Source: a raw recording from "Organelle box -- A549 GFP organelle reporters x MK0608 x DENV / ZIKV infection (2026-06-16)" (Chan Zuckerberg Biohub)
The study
A collection of live A549 human lung adenocarcinoma cells, each well carrying one GFP organelle marker and one mCherry virus reporter, with or without dengue or Zika virus, and with MK-0608 (an inhibitor of viral genome replication) or its solvent DMSO. It allows organelles and reporter to be compared across infection and drug.

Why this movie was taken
It is one of 16 fields listed for well D4: Zika virus plus MK-0608, 30 uM. Comparison wells are A4 (uninfected, DMSO), B4 (uninfected, MK-0608) and C4 (Zika, DMSO). Top left: GFP-SEC61B, endoplasmic reticulum (ER), maximum projection that may miss part of the cells' depth. Top right: label-free phase, one plane. Bottom left: mCherry pAL17, ZIKV translocation sensor; from general knowledge, such sensors are ER-anchored and designed to enter the nucleus when cut by viral protease. Bottom right: merge, GFP green, mCherry magenta. Four frames at 0, 6, 12 and 18 h after the first; filming began a few hours after virus addition, dose not given. 0.353 µm per pixel. Gamma 0.7, fixed contrast; bright parts can saturate. No bleaching, drift or focus correction. Fields may overlap and are not independent replicates.

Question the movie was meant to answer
In Zika-exposed cells given MK-0608, do the sensor's location, the ER or the cells change over 18 h, and if so how?

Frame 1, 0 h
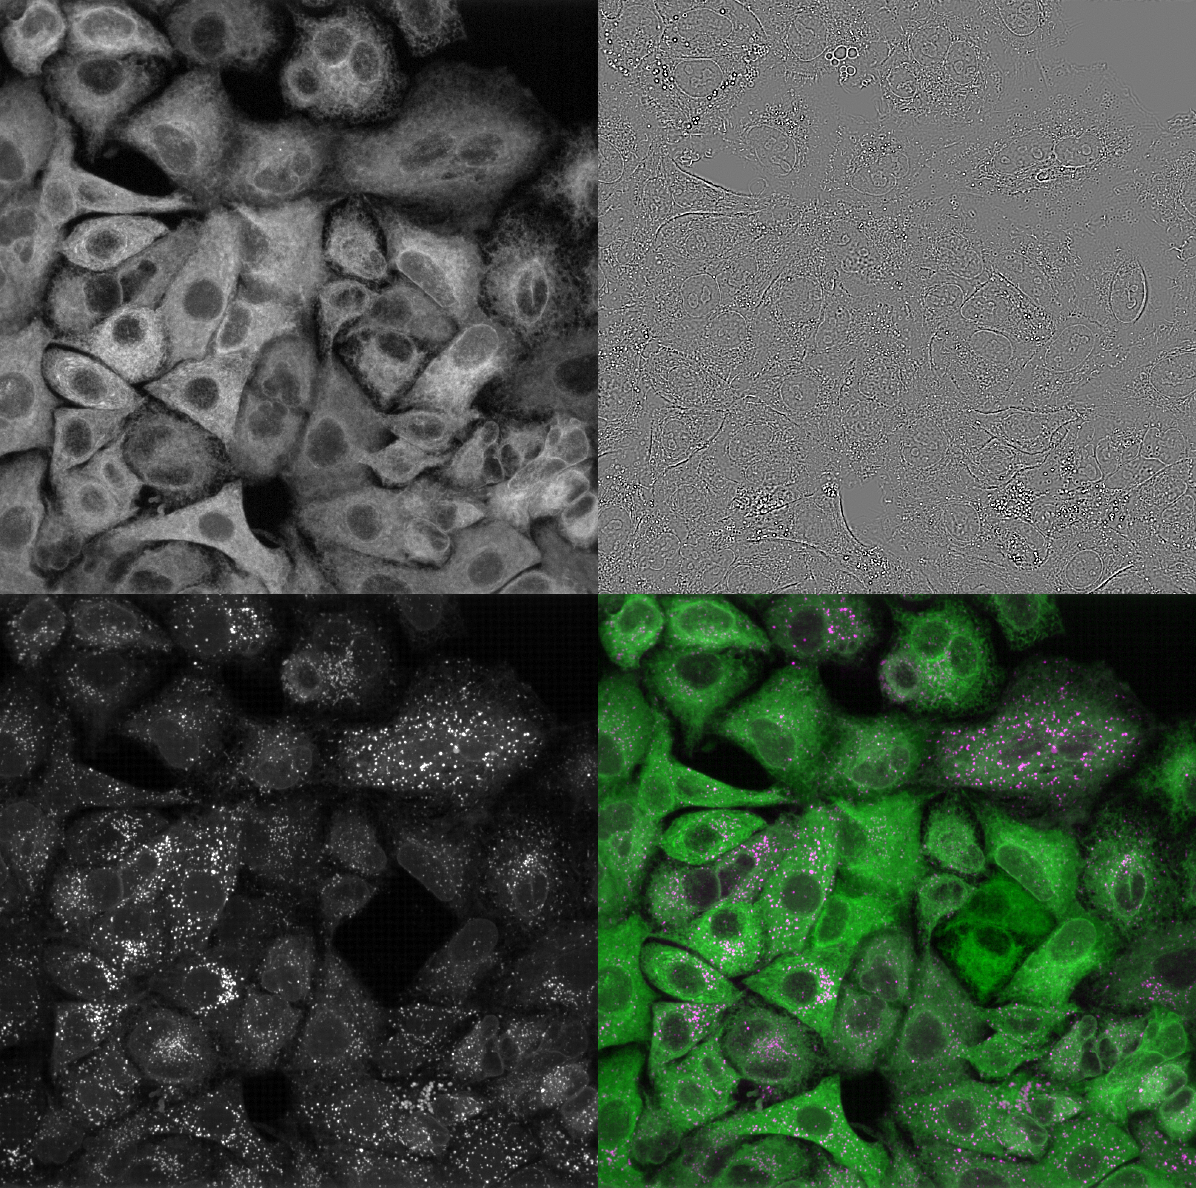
These A549 cells carry two ER reporters. SEC61B belongs to the translocon, the channel through which ribosomes feed new proteins into the ER. Zika uses the same membrane: its incoming RNA genome is translated there into a polyprotein, which host proteases and viral NS2B-NS3 cut, and the viral polymerase then copies the RNA in remodelled ER. MK-0608, a nucleoside analogue, should stop that copying but not entry or first translation, so little protease should accumulate. The sensor tests this: cutting should free mCherry to enter nuclei.

At this point the cells look like a spread, attached, nearly confluent layer, with several multinucleate cells. GFP-SEC61B marks nuclear envelopes and a reticulum that thins to a lacy edge, with no obvious collapse or large perinuclear ER mass. The sensor forms a faint cytoplasmic haze, some nuclear rims and many bright puncta, often clustered beside the nucleus, while most nuclei stay darker than the cytoplasm. I see no clear nuclear translocation. The puncta are probably lysosomes holding acid-resistant mCherry, or aggregates; nothing here identifies them as viral. Sensor level varies widely, and a GFP-positive pair near the centre lacks it, so those cells cannot report cleavage. Absence of signal this early cannot distinguish drug block from low or uninfected status.

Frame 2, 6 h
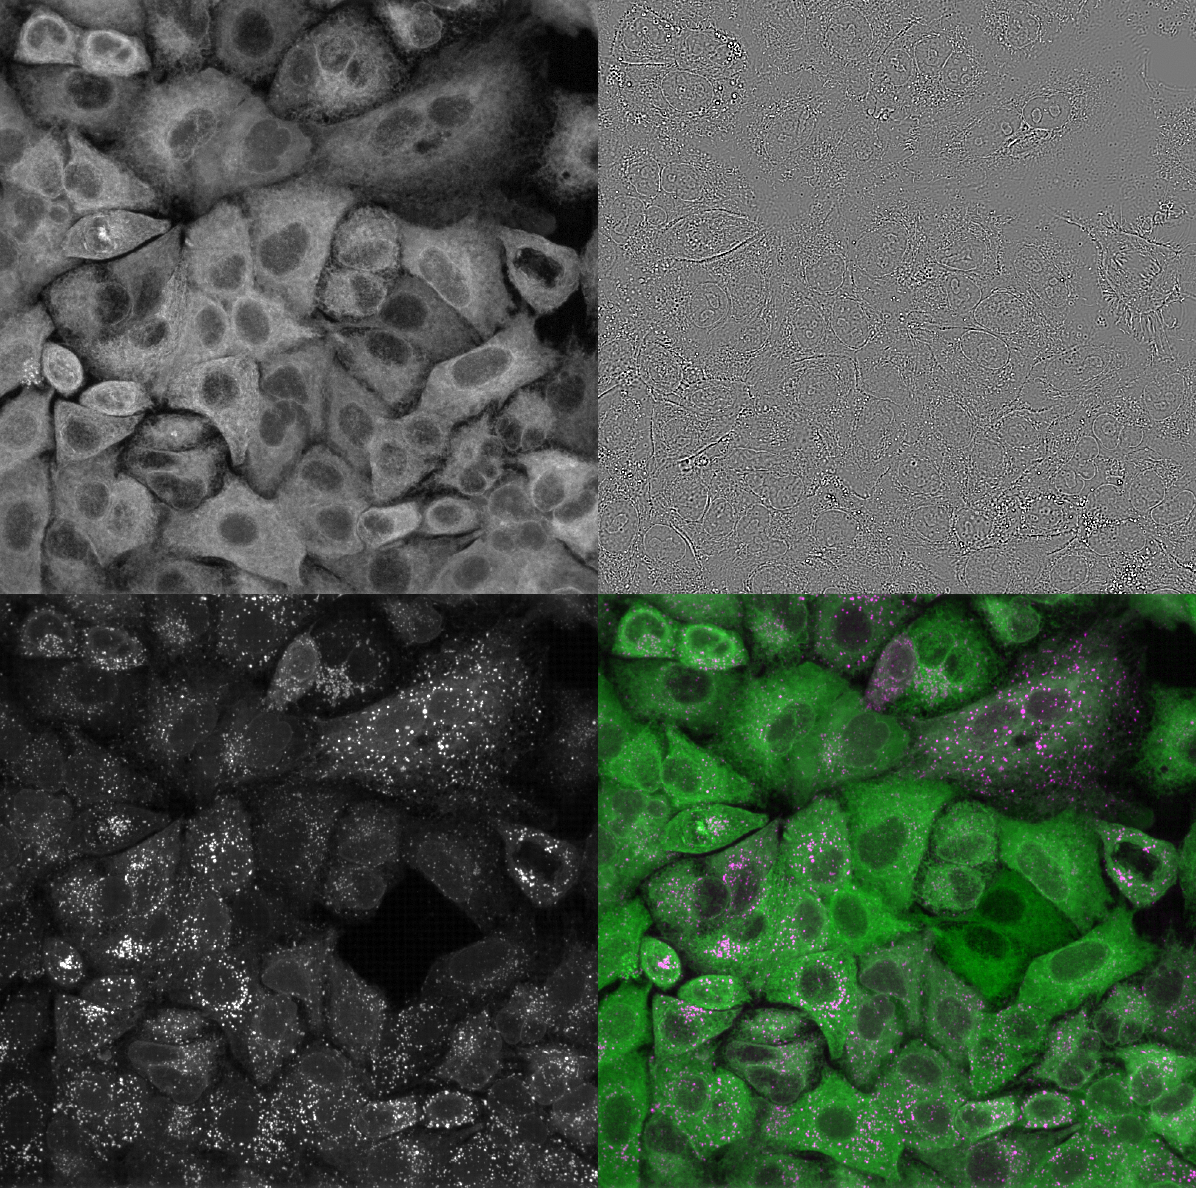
Over these six hours the cells move, spread and probably divide, while the sensor gives no convincing sign of viral protease. Neighbours have closed the gaps at upper left and lower centre. Near the right edge, one cell has rounded up on retraction fibres; SEC61B now surrounds a dark, irregular central zone without a clear nuclear rim. This fits mitosis, when ER is excluded from chromosomes and spindle, better than infection damage, but an early death is possible. Several compact, ER-bright pairs may be recent daughters, though no division was caught.

Most sensor-positive nuclei remain darker than their cytoplasm, and puncta persist. A small GFP-poor cell beside the upper multinucleate cell shows diffuse mCherry over nucleus and cytoplasm, but without clear nuclear enrichment; cell thickness could explain it. It was probably already there at 0 h, overlapping that neighbour. The sensor-negative pair remains so. The ER shows no shared collapse, consistent with blocked replication but equally with few infected cells or too little time.

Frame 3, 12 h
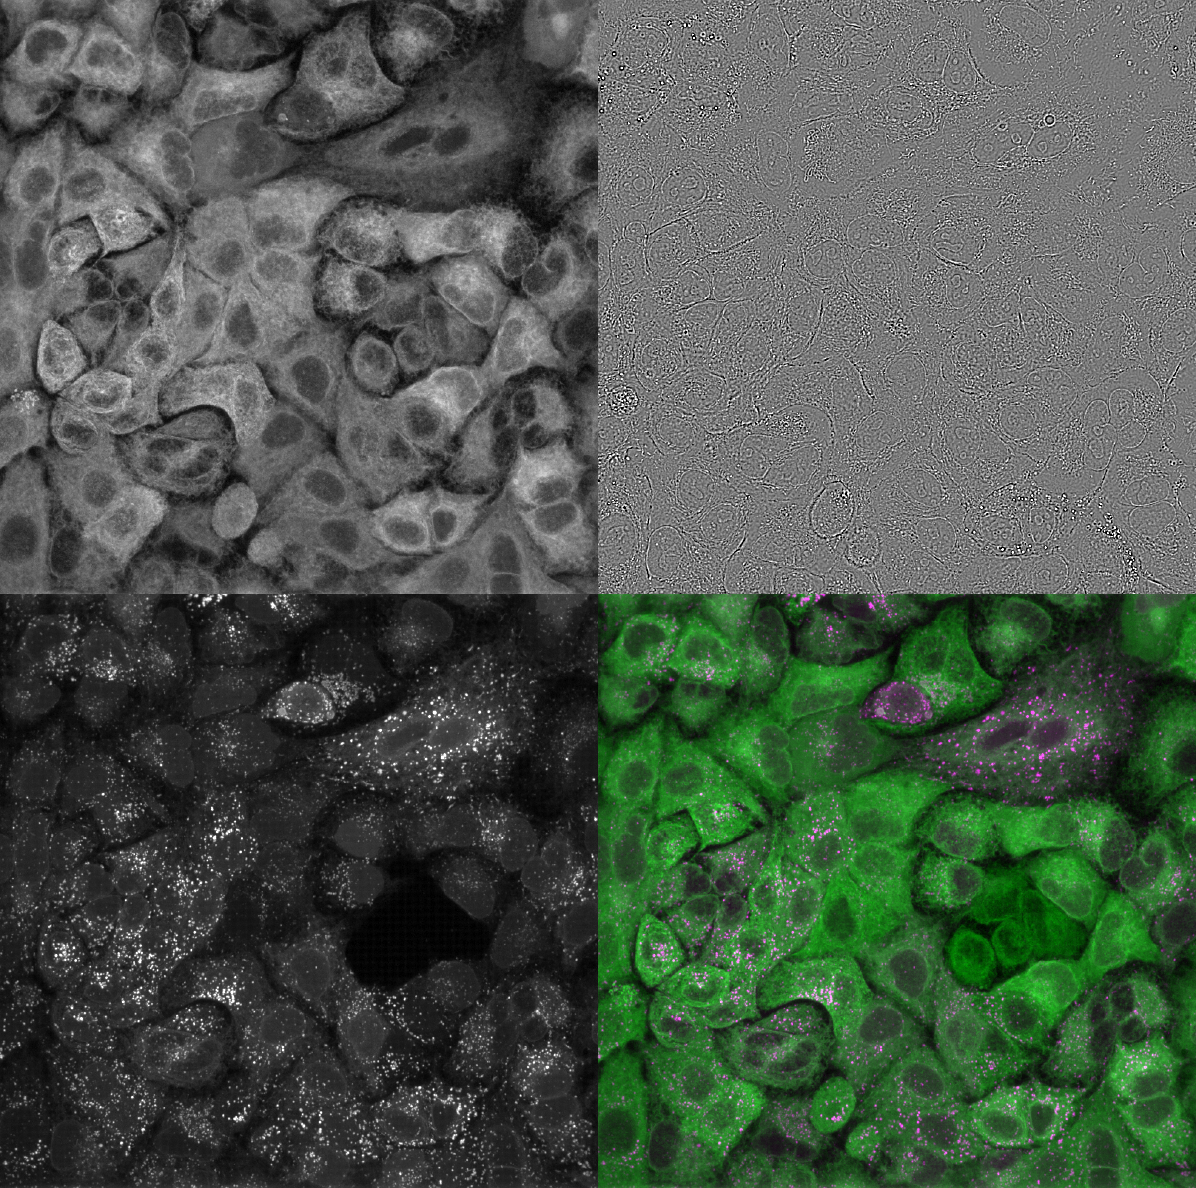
The sensor has begun to leave the ER for the nucleus in a minority of cells, so some viral protease is probably active despite MK-0608. Two compact cells beside the sensor-negative patch show it best: their nuclei, slightly dimmer than their cytoplasm at 6 h, are now about 1.6 to 1.7 times brighter. Thickness alone would not explain this, because uninfected wells B4 and A4, which hold equally compact cells, keep the sensor overlapping the ER. In a cell at the upper right corner a filled nucleus sits beside a compact SEC61B mass, perhaps early ER remodelling. Elsewhere the ER keeps its nuclear envelopes and lacy edges.

Most cells have not responded. In the large binucleate cell, puncta persist and both nuclei now stand out darker than the cytoplasm, as expected if mCherry remains uncut. The small GFP-poor cell has compacted against, or perhaps inside, its neighbour; its mCherry is diffuse over the nucleus but brightest at the rim, so it is ambiguous. In untreated infected well C4, many nuclei are already filled and ER masses are common, so low infection alone is a weaker explanation here and partial drug block a better one.

The sensor-negative pair has become a patch of probably four cells, two of them small and rounded. Division of both parents fits best, with daughters inheriting the lack of sensor, and argues against strong general toxicity. Two smooth, rounded cells near the lower edge could be dividing, loosely attached or dying.

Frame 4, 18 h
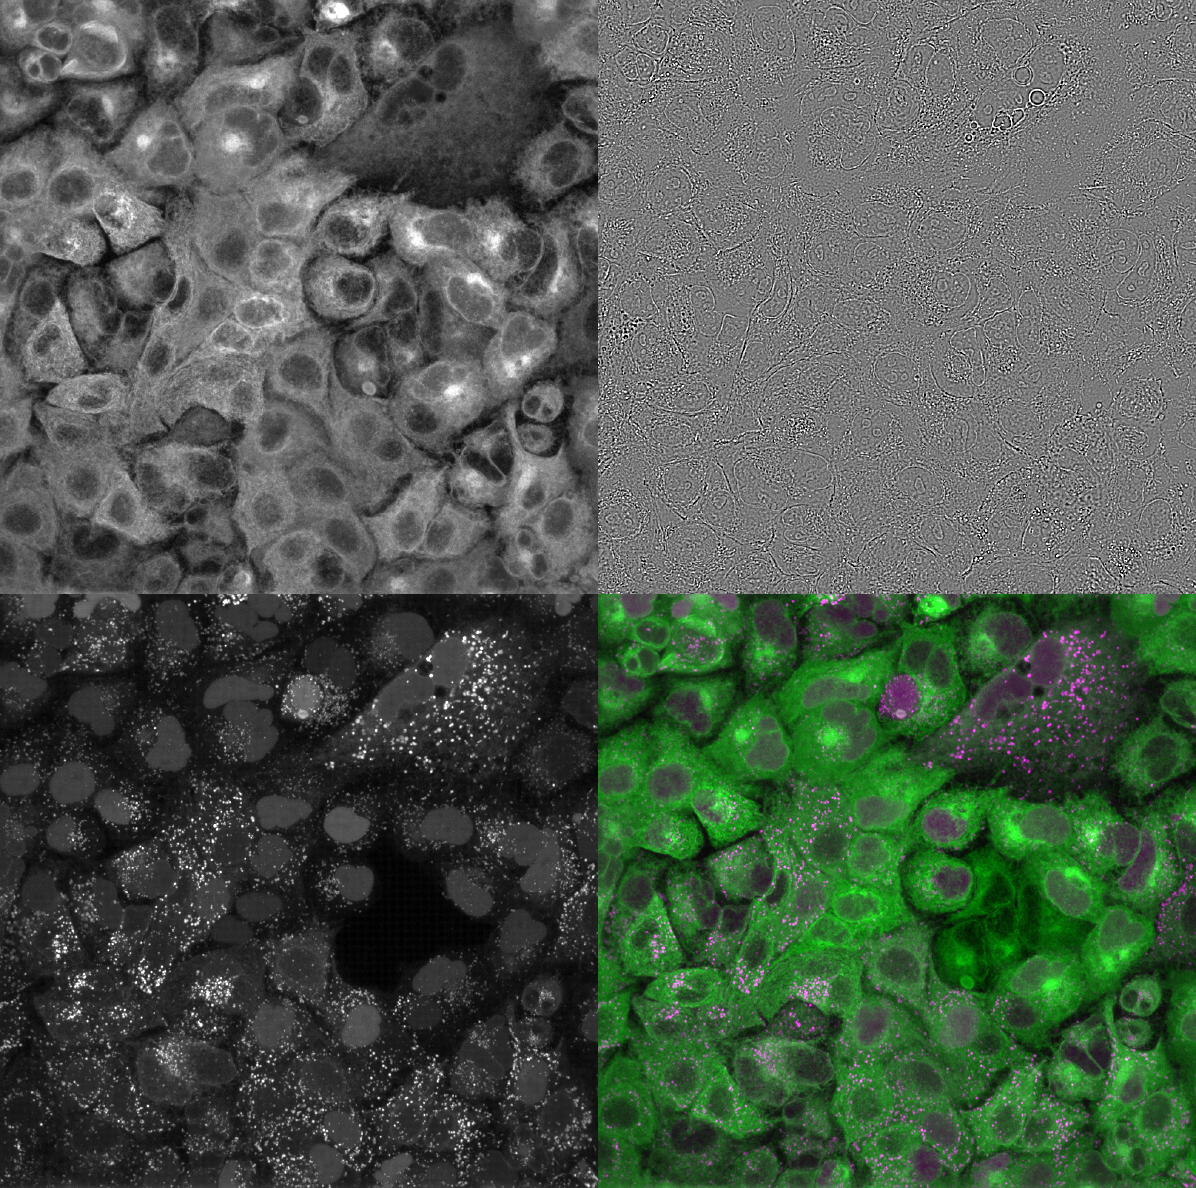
Viral protease now appears active in many cells despite MK-0608: the release that had begun in a few cells at 12 h has spread, and the sensor fills many nuclei, which become brighter than their cytoplasm. The large binucleate cell is a clear new case, because both its nuclei were darker than its cytoplasm at 12 h and are now about 1.2 times brighter while its puncta persist. In the two compact cells that led at 12 h, the ratio has risen to about six as the cytoplasm empties of sensor. The small GFP-poor cell's rim also gives way to nuclear filling. Other nuclei, especially in the lower left, remain dark, so the response is uneven.

SEC61B meanwhile gathers into bright masses beside several nuclei, as Zika-remodelled ER does in other work, where such perinuclear clusters hold viral proteins and double-stranded RNA (PMC10754076). At least two lie in the sensor-negative patch, whose cells may be infected but cannot report cleavage. The layer stays intact, without widespread death.

Neither uninfected well, with drug (B4) or without (A4), shows this nuclear filling or a rise in compact ER masses by 18 h, so drug, time or host cleavage alone are unlikely causes. Untreated infected cells (C4) had reached a similar or greater degree of release by 12 h. The simplest reading is that MK-0608 slowed the infection, by roughly one six-hour interval, without stopping it; incomplete block or declining drug would both do this. The C4 fields are sparser, so a difference in virus received per cell could contribute.

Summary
Zika virus translates its genome on the ER and copies it in remodelled ER membrane. MK-0608 should stop the copying but not the first translation. The ER-anchored sensor reports viral protease by releasing mCherry into nuclei. At 0 h most A549 nuclei were darker than their cytoplasm, and SEC61B marked nuclear envelopes and a lacy reticulum. By 6 h the cells had moved and closed gaps, and one had probably entered mitosis. By 12 h the layer was more crowded, the sensor-negative pair had probably become about four cells, and a minority of cells had begun to release sensor, their nuclei turning brighter than their cytoplasm; the large binucleate cell still had dark nuclei. Between 12 and 18 h mCherry filled many nuclei, including both in the binucleate cell, and SEC61B gathered into bright masses beside several nuclei. The layer stayed intact. Viral protease probably accumulated late despite the drug, at uneven levels between cells.

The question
Yes: the sensor and the ER both change. Sensor mCherry starts to enter a few nuclei between 6 and 12 h and many between 12 and 18 h, while others stay dark. SEC61B masses are rare at 12 h and lie beside several nuclei at 18 h. The cells crowd and probably divide from 0 to 18 h, without widespread death. Uninfected cells with MK-0608 (B4) or DMSO (A4) show neither nuclear filling nor a rise in compact ER masses, so drug and time alone are unlikely causes. Zika-infected cells in DMSO (C4) reach a similar or greater degree of release by 12 h and go further by 18 h, with more ER masses and some blebbing cells. A second field of this drug-treated well follows the late course seen here. MK-0608 therefore appears to delay and weaken infection rather than abolish it. In Vero cells, half-maximal doses of this compound (7-deaza-2'-C-methyladenosine) against Zika ranged from about 1 to 20 µM by assay (PMC4862633), so incomplete block at 30 µM is plausible. The limits are one well per condition, sparser cells in the C4 fields, six-hour sampling, and no direct measure of viral RNA.

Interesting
1. Sensor puncta persist in the binucleate cell while its nuclei fill. One sensor pool may be out of protease's reach, perhaps in lysosomes. Uninfected cells carry similar puncta, so they are not a product of infection. The coexistence is clear; the location is a guess. A lysosomal dye and a cleavage-dead sensor would test it.

2. Nuclear release and ER masses do not always coincide. At 18 h some cells, including the binucleate cell and two neighbours near the left edge, have filled nuclei without an obvious SEC61B mass, whereas others have both. The sensor may respond to less viral protein than ER clustering needs. The masses in sensor-negative cells cannot settle this, because those cells cannot report cleavage. In dengue-infected cells carrying a similar reporter, nuclear signal and perinuclear ER intensity rose together (PMC9640912). I am moderately sure, since the projection may miss depth. Hourly imaging followed by NS3 and double-stranded RNA staining would test it.

3. The small GFP-poor, mCherry-rich cell appears to lie within its neighbour from 12 h, and its nucleus is mCherry-filled at 18 h. It could be engulfed alive (entosis) or simply overlapping. A similar-looking nested cell in uninfected well A4 suggests that infection is not required. Confidence is low. Z-stacks with a membrane dye would tell these apart, and ROCK inhibition would test entosis.

